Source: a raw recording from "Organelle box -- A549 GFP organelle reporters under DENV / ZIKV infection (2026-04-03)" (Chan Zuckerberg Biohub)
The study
Live A549 human lung adenocarcinoma cells, each well carrying one GFP-tagged organelle marker, were imaged in 3D every 6 h on a spinning-disk confocal, either uninfected or after addition of dengue or Zika virus.

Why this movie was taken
It is one of 9 Zika fields with the GOLGA2 marker (well D5), in a collection made to compare organelles across conditions; dengue (well C5) and uninfected (wells A5, B5) fields share its layout and fixed contrast. Nobody chose it for what it shows, and it may be uneventful. Left: GFP-tagged GOLGA2, a Golgi marker, as the archive's maximum projection, which may not span the full cell depth; shown at reduced size with gamma 0.7, and the brightest parts can saturate. Right: label-free phase of the same field, one plane. Scale 0.352 µm per pixel. Only 4 frames, at 0, 6, 12 and 18 h after the first; filming began a few hours after virus was added, exact delay and dose not given. No channel reports which cells are infected. Cells can move, divide or detach unseen between frames. Bleaching, drift and focus are uncorrected, and fields of one well may overlap.

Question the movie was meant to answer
Do the Golgi marker's distribution and brightness, and the cells' number and appearance, change over 18 h in the Zika well, and if so, how?

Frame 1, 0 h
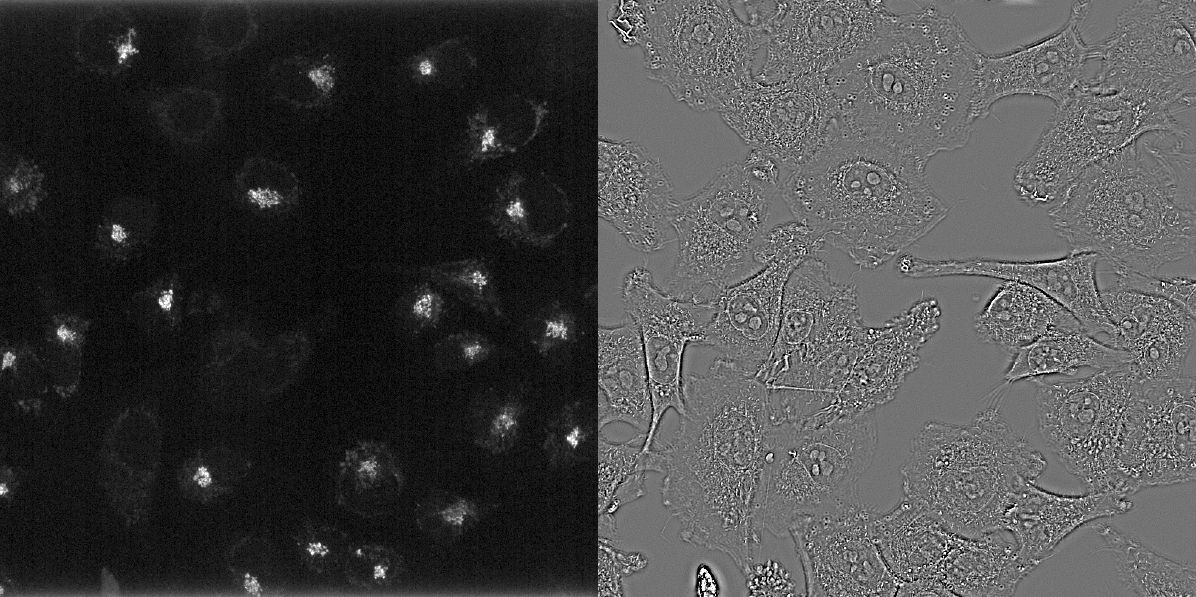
These A549 cells carry GFP-tagged GOLGA2 (GM130), a matrix protein on the cis face of the Golgi, where cargo arrives from the ER. In other work, GM130 helps tether incoming vesicles and supports the linking of stacks into a ribbon, which dynein and microtubules hold near the centrosome. Zika replicates on remodelled ER membranes, buds into the ER lumen and leaves through the Golgi, where its prM protein is cleaved late in transit. The experiment asks whether this burden, or the cell's response to it, disperses, shrinks or dims the Golgi.

At this point, a few hours after virus addition, most cells keep an interphase-like Golgi: one compact, knotted GOLGA2 cluster on one side of the nucleus, with individual elements just resolved. Weaker signal spreads around many nuclei, possibly marker outside the Golgi or cellular autofluorescence. A few cells show only this faint perinuclear signal and no bright cluster. Such cells also occur in the uninfected wells, so low expression of the tagged protein explains them better than virus-driven Golgi dispersal.

Phase shows a subconfluent sheet of mostly flat, well-attached cells with clear nuclei and nucleoli, beside open substrate. Two small bodies sit at the lower edge. One is refractile and glows evenly without any Golgi structure, so it is probably debris or a dead remnant; the other is coarsely granular and may be a dying cell. Nothing here identifies which cells are infected.

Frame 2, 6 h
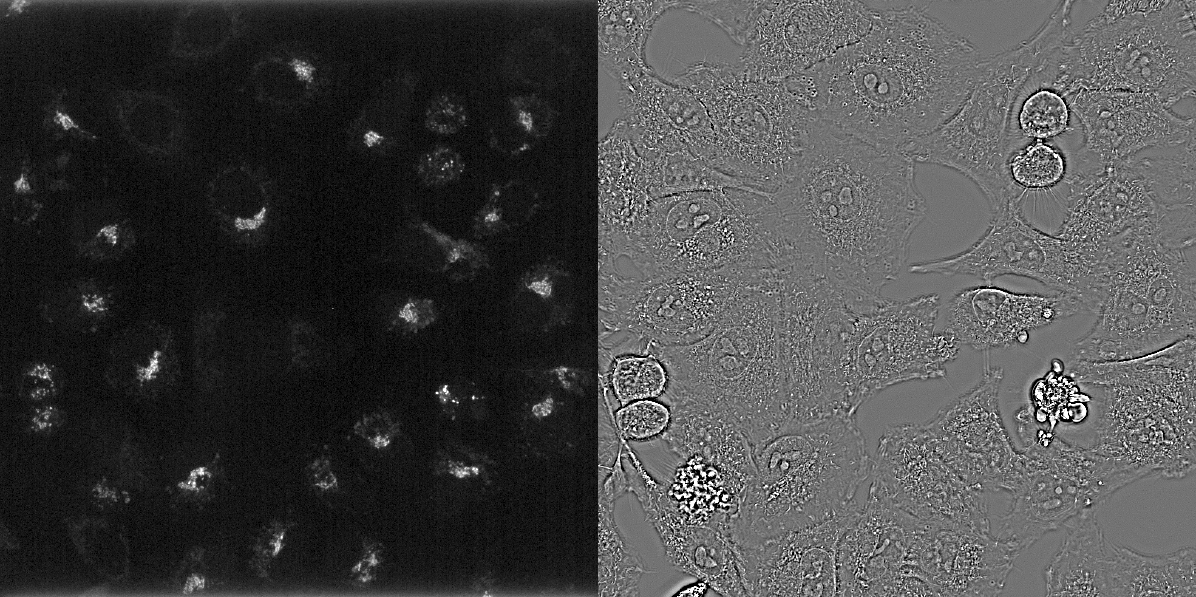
Over these six hours the A549 cells kept cycling, and the clearest Golgi dispersal comes with division. Two touching pairs of rounded cells look like sister cells in late mitosis or just after it. In the upper pair, GOLGA2 is scattered as small puncta over a haze; in the left pair it is gathered into coarser patches, probably a later stage of reassembly. In other work, CDK1 phosphorylates GM130 at mitotic entry, blocking its binding to the tether p115 so the ribbon breaks up; dephosphorylation then lets the Golgi rebuild in each daughter.

A blebbed, shrunken cell on the right, probably apoptotic, holds GOLGA2 in a few intense, separate blobs, consistent with Golgi breakup during death. A second coarsely granular body at lower left may also be dying. Neither can be attributed to Zika.

Most flat cells still have one compact juxtanuclear Golgi, and the sheet covers more of the substrate, so no field-wide Golgi collapse is evident.

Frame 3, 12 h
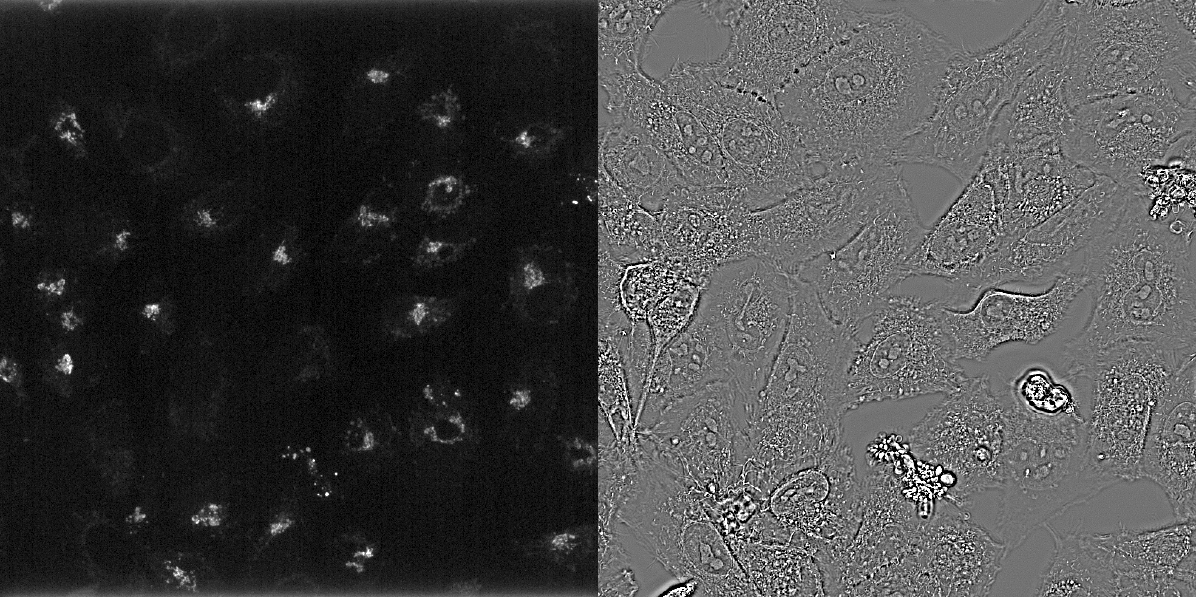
The A549 cells are leaving mitosis and rebuilding their Golgi while some neighbours die, and a few living cells now hold the Golgi in a new shape, a ring beside the nucleus. The upper rounded pair is gone, and flat cells with assembled GOLGA2 clusters occupy its place. At lower left, two compact cells, possibly the other pair displaced upward, hold separate, tighter clusters. This supports mitotic, reversible dispersal, though six-hour gaps leave cell identities unproven.

The blebbed cell has condensed into a small refractile body, as expected of late apoptosis. Three other shrunken bodies, near the bottom centre, at the right edge and at lower left, overlap GOLGA2 specks or a small clump; the last is probably the granular body of 6 h. Zika cannot be shown to be the cause.

Two cells carry GOLGA2 as a ring about 10 µm across, and one at the right edge shows part of a ring. Where nucleoli can be seen they lie outside it, so the Golgi encircles a patch of cytoplasm next to the nucleus, and one ring has a bright patch inside. In other work, Zika gathers ER into a compact, often doughnut-shaped factory beside the nucleus, with GM130 around it and at its core [PMC8699624], and its replication vesicles cluster on one side of the nucleus in A549 cells [PMC13288479]. That is probably what the Golgi surrounds here, though no viral marker shows it. Most clusters remain compact; they are smaller and dimmer than at first, but uninfected fields fade about as much.

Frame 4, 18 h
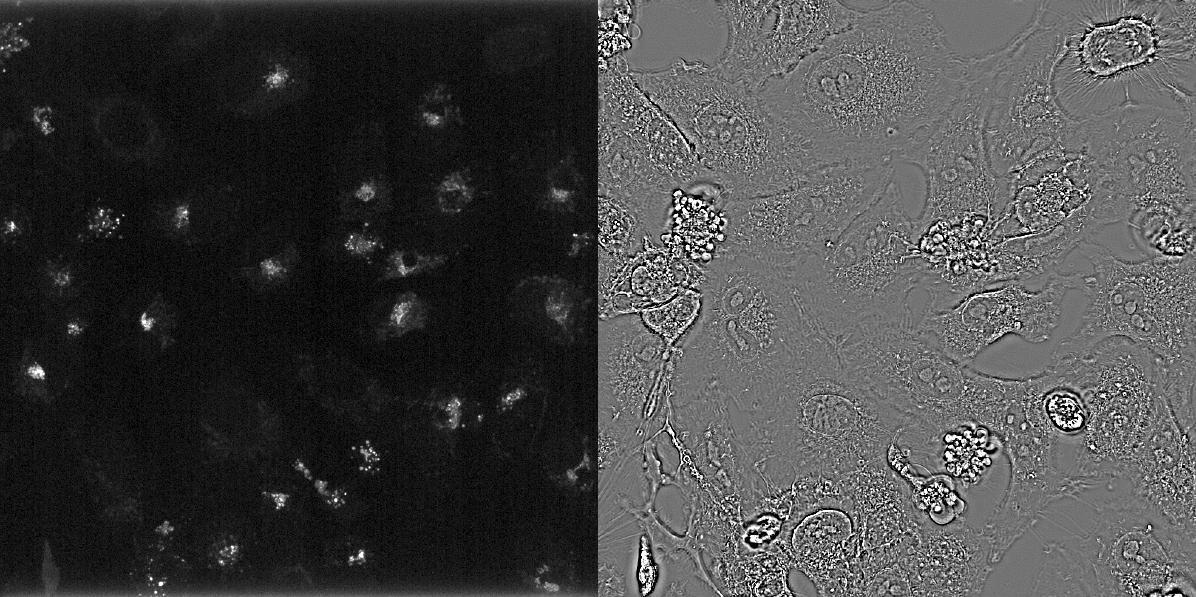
Cell death now spreads through the sheet and takes over from mitosis as the clearest setting for Golgi breakup. At least four more cells, at left, right of centre, in the upper-left corner and near the bottom, have become grape-like clusters of blebs; living cells, including a granular one with a one-sided Golgi near the bottom, occupied all but the corner site at 12 h. Each overlaps scattered GOLGA2 puncta instead of one compact cluster. In other work, apoptotic caspases irreversibly cleave golgins, taking the Golgi apart [PMC4635215]. Cells at lower left have also retracted, leaving thin strands and bare substrate.

Uninfected fields show only occasional dying cells over the same 18 h, so this wave probably belongs to infection. It also fits other work in which Zika-infected A549 cells begin rounding about 24 h after infection [PMC9431523]. Without an infection marker, no single death can be assigned to the virus.

Most surviving flat cells keep a juxtanuclear Golgi, so death, more than Golgi collapse in living cells, dominates. One ring-like Golgi persists in a retracting cell with coarse cytoplasm. The nucleus lies clearly beside the ring, which favours a lasting juxtanuclear compartment, such as a viral factory, over a brief post-division state. The other rings are no longer clear. One spiky, rounded cell at upper right, dim in GOLGA2 like the flat cells there at 12 h, could be entering mitosis or detaching.

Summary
The Golgi of these A549 cells is a linked ribbon gathered beside the nucleus, and GOLGA2 (GM130) marks its cis side. From other work, Zika buds into the ER and must leave through this Golgi, while mitosis and apoptosis each dismantle the ribbon by their own routes.

At 0 h most cells kept one compact juxtanuclear cluster in a subconfluent sheet. By 6 h the cells covered more substrate, and two rounded pairs, probably late-mitotic or newly divided sisters, held scattered or coarse GOLGA2 patches while one cell was blebbing and another body was granular. By 12 h the upper pair was gone and flat cells with assembled clusters lay nearby, consistent with post-mitotic rebuilding. Several shrunken bodies carried loose GOLGA2, and two cells, with a third in part, had the Golgi drawn into a ring beside the nucleus. By 18 h at least four more cells had become grape-like and held scattered puncta, and cells at lower left had retracted. Most surviving flat cells still kept a gathered Golgi.

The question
Largely answered for this field, and partly for Zika. GOLGA2 distribution changes in individual cells: it scatters in dividing pairs (6 h) and dying cells (6, 12 and especially 18 h), and rings a juxtanuclear area in a few (12, 18 h). No general Golgi collapse is visible. Median cluster signal falls about 40% over 18 h, but it falls 28–42% in three uninfected fields from two wells, so fading is not specific to Zika.

Death separates the conditions. Highly refractile, mostly dying material grows from about 100 to 3,000 µm² here and to about 1,900 µm² in a second field of this well; a dengue field reaches about 1,700 µm² at 12 h, while the uninfected fields stay below 400 µm². Living cells with a gathered Golgi number about 25 at 0 h and roughly 17–23 at 18 h, depending on the count, whereas uninfected fields rise from 17–20 to 27–31 clusters, though from a sparser start. Death and lost growth are therefore probably linked to infection. With one Zika well and no infection marker, no individual cell can be assigned.

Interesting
1. The Golgi rings are about 10 µm across and lie beside the nucleus, and one persists or recurs at 18 h. A second Zika field shows similar rings at 12 and 18 h; none were seen in three uninfected fields, where ring-shaped signal follows the nuclear rim. The Golgi probably wraps a Zika factory: a doughnut-shaped viroplasm bordered by GM130 is known in infected astrocytoma cells [PMC8699624], and one-sided clusters of replication vesicles in A549 cells [PMC13288479]. Moderate confidence. Test: stain for Zika envelope or dsRNA, ER and centrosome, and count rings blind in all wells.

2. Near the bottom, a large oval outline at 12 and 18 h overlaps a compact GOLGA2 cluster. It could be one cell inside or beneath another (entosis), a vacuole or a large nucleus. Low confidence. Test: examine the 3D stack with membrane and DNA dyes, then try ROCK inhibition, which blocks entosis.

3. Dying cells keep GOLGA2 as discrete puncta rather than losing it into a haze, suggesting that the marker stays on Golgi fragments. A rare dying cell in an uninfected field looks the same, so this is probably a feature of death rather than of Zika. Moderately confident of the pattern, less of the cause. Test: add a caspase inhibitor and a second Golgi membrane marker, imaging every few minutes.

